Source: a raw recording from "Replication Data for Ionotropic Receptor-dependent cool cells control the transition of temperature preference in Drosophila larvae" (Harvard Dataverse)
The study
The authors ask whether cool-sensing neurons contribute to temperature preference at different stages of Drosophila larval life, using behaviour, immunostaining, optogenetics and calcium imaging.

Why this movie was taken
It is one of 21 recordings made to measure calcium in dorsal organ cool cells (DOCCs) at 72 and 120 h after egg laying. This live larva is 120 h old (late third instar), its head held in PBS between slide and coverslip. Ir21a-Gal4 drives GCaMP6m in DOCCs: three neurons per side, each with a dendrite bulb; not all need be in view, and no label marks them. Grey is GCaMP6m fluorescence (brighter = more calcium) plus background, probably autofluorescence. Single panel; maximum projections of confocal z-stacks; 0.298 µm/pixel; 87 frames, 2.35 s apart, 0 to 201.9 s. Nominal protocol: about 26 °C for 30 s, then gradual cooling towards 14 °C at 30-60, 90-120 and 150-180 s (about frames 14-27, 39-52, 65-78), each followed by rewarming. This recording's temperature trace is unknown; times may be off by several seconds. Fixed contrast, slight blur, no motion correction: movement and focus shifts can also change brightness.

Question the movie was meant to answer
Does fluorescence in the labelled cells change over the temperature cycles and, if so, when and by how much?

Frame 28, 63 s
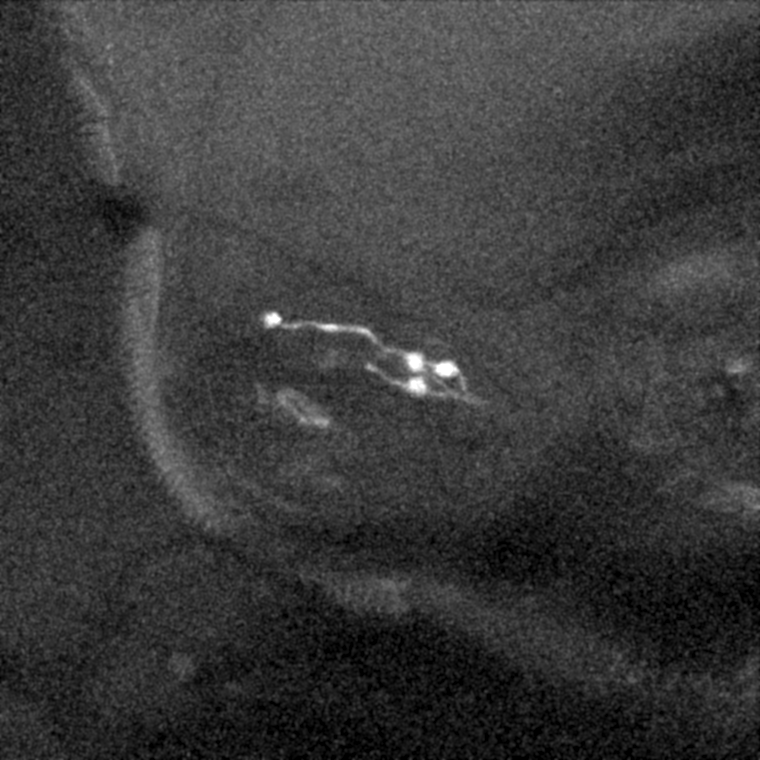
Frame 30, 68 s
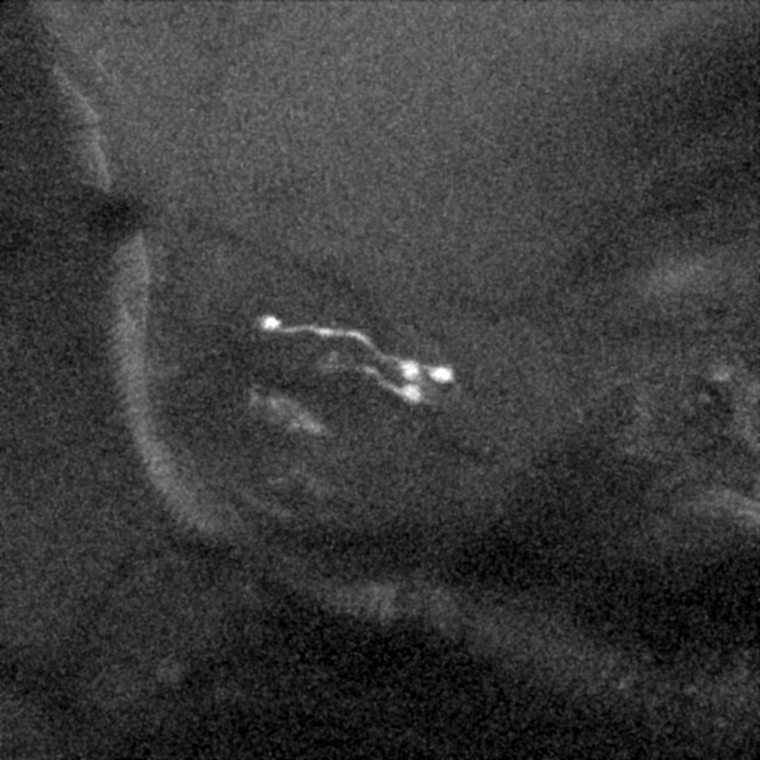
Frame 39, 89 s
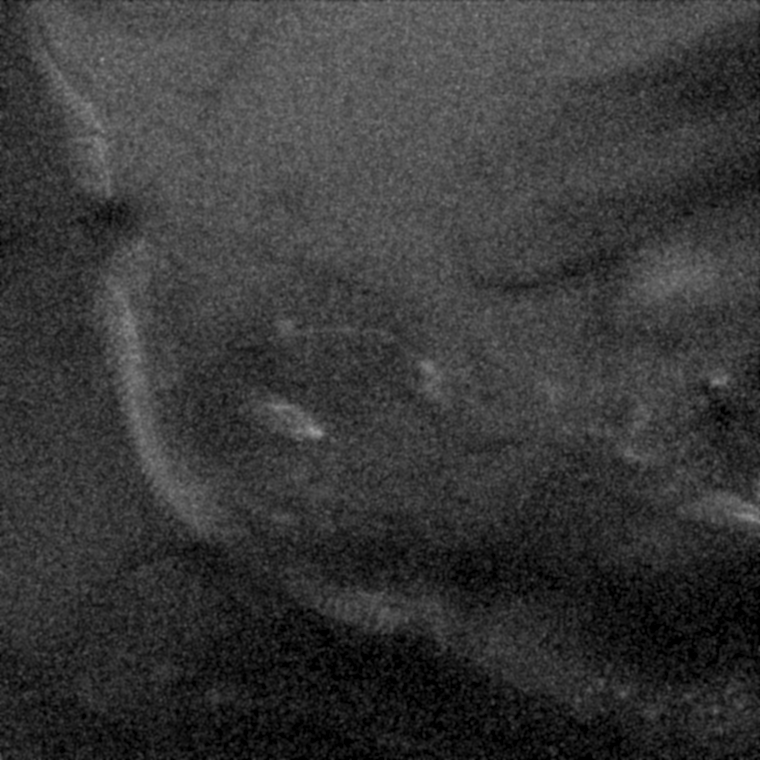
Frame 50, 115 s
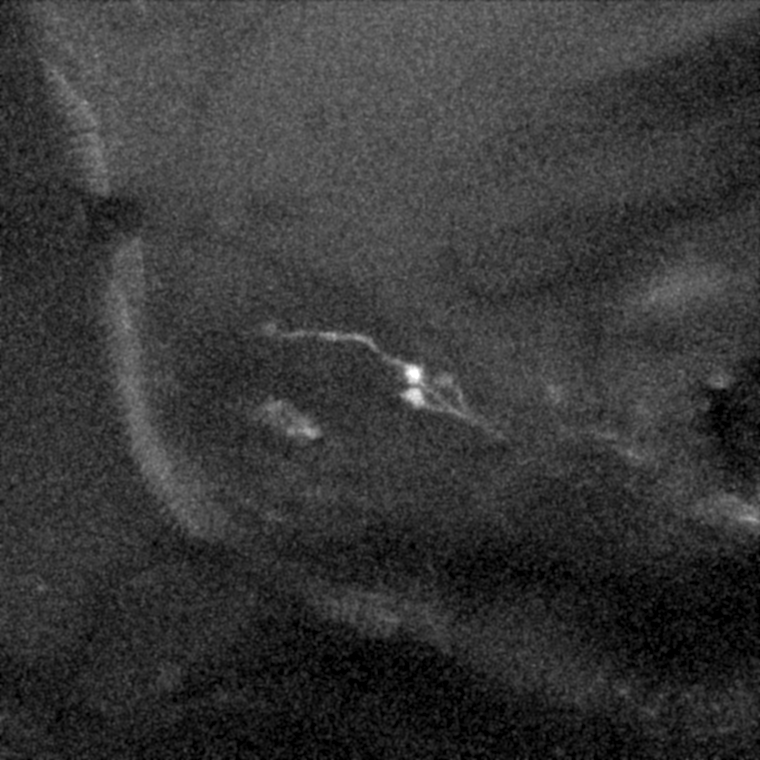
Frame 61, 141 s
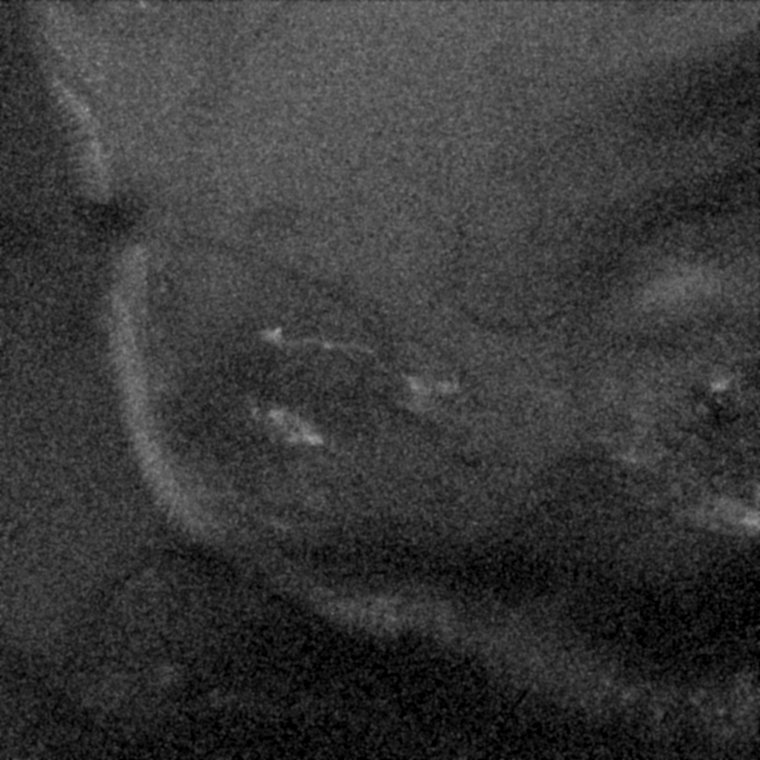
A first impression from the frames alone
A third cool cell reaches its bright state about 24-26 s after its partners in every cycle, but switches off with them. Seen: the front pair jump at 31-33, 92-94 and 153-155 s. The third soma stays dim through most of each cooling and brightens strongly only at about 56-59, 115-120 and 178-181 s. It then falls at nearly the same time as the pair. Known: one slower, colder-activated B-type DOCC exists beside two A-type cells (PMC11459462). Unusual: the delay is very long, the cell lies behind the pair rather than foremost, and its brief active window sits near the expected temperature minimum. Inference: its threshold may be much colder, or its drive may build up slowly. A pure cold threshold might predict that it switches off before the pair, which is not evident. A focus shift coincides with each final jump, so the exact onset is uncertain.

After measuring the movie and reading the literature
Late cool-cell brightening is probably a focus shift
In one larva, a third cool-sensing neuron looks as if it switches on about 25 seconds after its two partners in each of three coolings, but its thin fibre lights up within about 5-9 seconds of theirs and other structures change as the cell body jumps, so most of the delay is probably a shift in imaged depth.

The tests that would settle this, raw depth stacks or a calcium-independent marker, were not available, and unlabelled structures gave no clear answer about focus. What follows is a judgement from labelled structures in one cell of one larva.

Cooling excites three neurons in each dorsal organ of the fly larva. Here two light up together early in each cooling, and the third soma, just behind them, appears to do so about 25 s later, in 3 of 3 cycles: 56-61, 117-120 and 178-181 s, against 33-38, 92-94 and 153-157 s. It falls at about the same time as they do.

The brightness pattern is real, but the calcium reading is not supported. The strongest evidence is a fine fibre that joins the third soma. In 3 of 3 cycles it is visible within about 5-9 s of the partners, and it makes no step when the soma jumps (61, 64, 61, 60 across frames 25-28). A bright fibre on a silent body a few micrometres away for 16-21 s is unlikely. Next, in cycle 1 the soma falls from 26 to 5 as its partners switch on, as if it left the imaged volume. Similar dips in cycles 2 and 3 are less telling, because they follow on from rewarming and the partners also sank. Finally, other structures change with the jump. A dendrite bulb brightens in 3 of 3 cycles, and a posterior fibre fragment fades in 2 of 3 measured (79 to 19 in a single frame in cycle 1). That fragment is visible when the pair is dimmest, so it does not simply follow the pair's calcium.

I infer that cooling moves the sample so the third soma sits at the stack's edge until late in each cooling. A maximum projection of a finite stack could produce exactly this; the source Methods mention correction for thermal focus drift. I put it at 75%. Against it: no clear unlabelled focus step, a dim soma that is not broadened, a dendrite shaft that also rises in cycles 2 and 3, and frame-step correlations that are uneven, with the posterior fragment of the wrong sign in cycle 2.

A smaller genuine lag remains possible. The nearest paper opened, PMC11459462, describes two quick A-type cells and one slower, most anterior B-type cell. In 3 of 5 other movies an anterior third soma appears about 5-20 s late by eye, which fits that known cell, though in one of them the soma also fades from view first. None of the five shows a rear soma delayed like this one. The source passages read do not discuss differences in onset between cells. Nothing new is left that I can support, and this should not be carried forward as a cold-threshold or slow-drive neuron.

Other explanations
(1) True late or colder activation with essentially all 24-26 s real, about 8%. For: 3 of 3 cycles, a slower B-type DOCC is known, no clear unlabelled focus step. Against: early neurite signal in 3 of 3 cycles, cycle-1 dip, coincident bulb and posterior changes, rear position (B-type is described as most anterior).
(2) Mixture: a real lag of some seconds plus focus, about 15% as the main account. For: neurite appears about 5-9 s after the pair; soma ramps 37->91 over frames 19-25. Against: neurite onset may itself be set by focus.
(3) Partners inhibit the third cell, then release it, under 2%. Against: its neurite is bright during the dim period.
(4) Saturation, display or bleed-through: the pair is clipped, but the dim third soma is resolved and far from clipped, so this does not make the jump.

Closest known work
Nearest: PMC11459462 (opened): two A-type and one B-type DOCC; A-type respond faster and together; B-type is most anterior with shorter dendrite; it cites Klein 2015 for activation at about 32 C (A) and 26 C (B). Same: two together, one later. Differs: here the late cell is at the rear and the delay is probably mostly optical. Left as new: nothing that I can support biologically.
PMC8055001 (opened): source paper; pooled cells, thermal focus drift acknowledged.
PMC9701816 (passages opened): same imaging approach with focus-drift correction; no A/B result in passages seen.
PMC10641456 (passages opened): averages all cool neurons because identity is hard to assign in compressed older larvae; no delayed rear cell in passages seen.
PMC4851551 (not opened): Ir21a and Ir25a required for DOCC cooling responses.

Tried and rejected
Registration with an unsupported option failed and was replaced. A first neurite window drifted onto the axon bundle and was re-anchored to the upper soma. Focus indices from the oval body and upper right field were inconclusive. Soma width as a defocus test was negative. Step correlations with the third soma over cycles 1, 2, 3: lower dendrite r=0.86, 0.35 (p=0.32), 0.72; bulb 0.56, 0.58, 0.49 (all p>0.05); posterior fragment -0.72, +0.45 (p=0.20, wrong sign), -0.21 (p=0.56); shaft 0.55 (p=0.10), 0.88, 0.63. A tracked montage of 6_20_1426 was cropped wrongly and is not used. Two literature searches were off-topic.

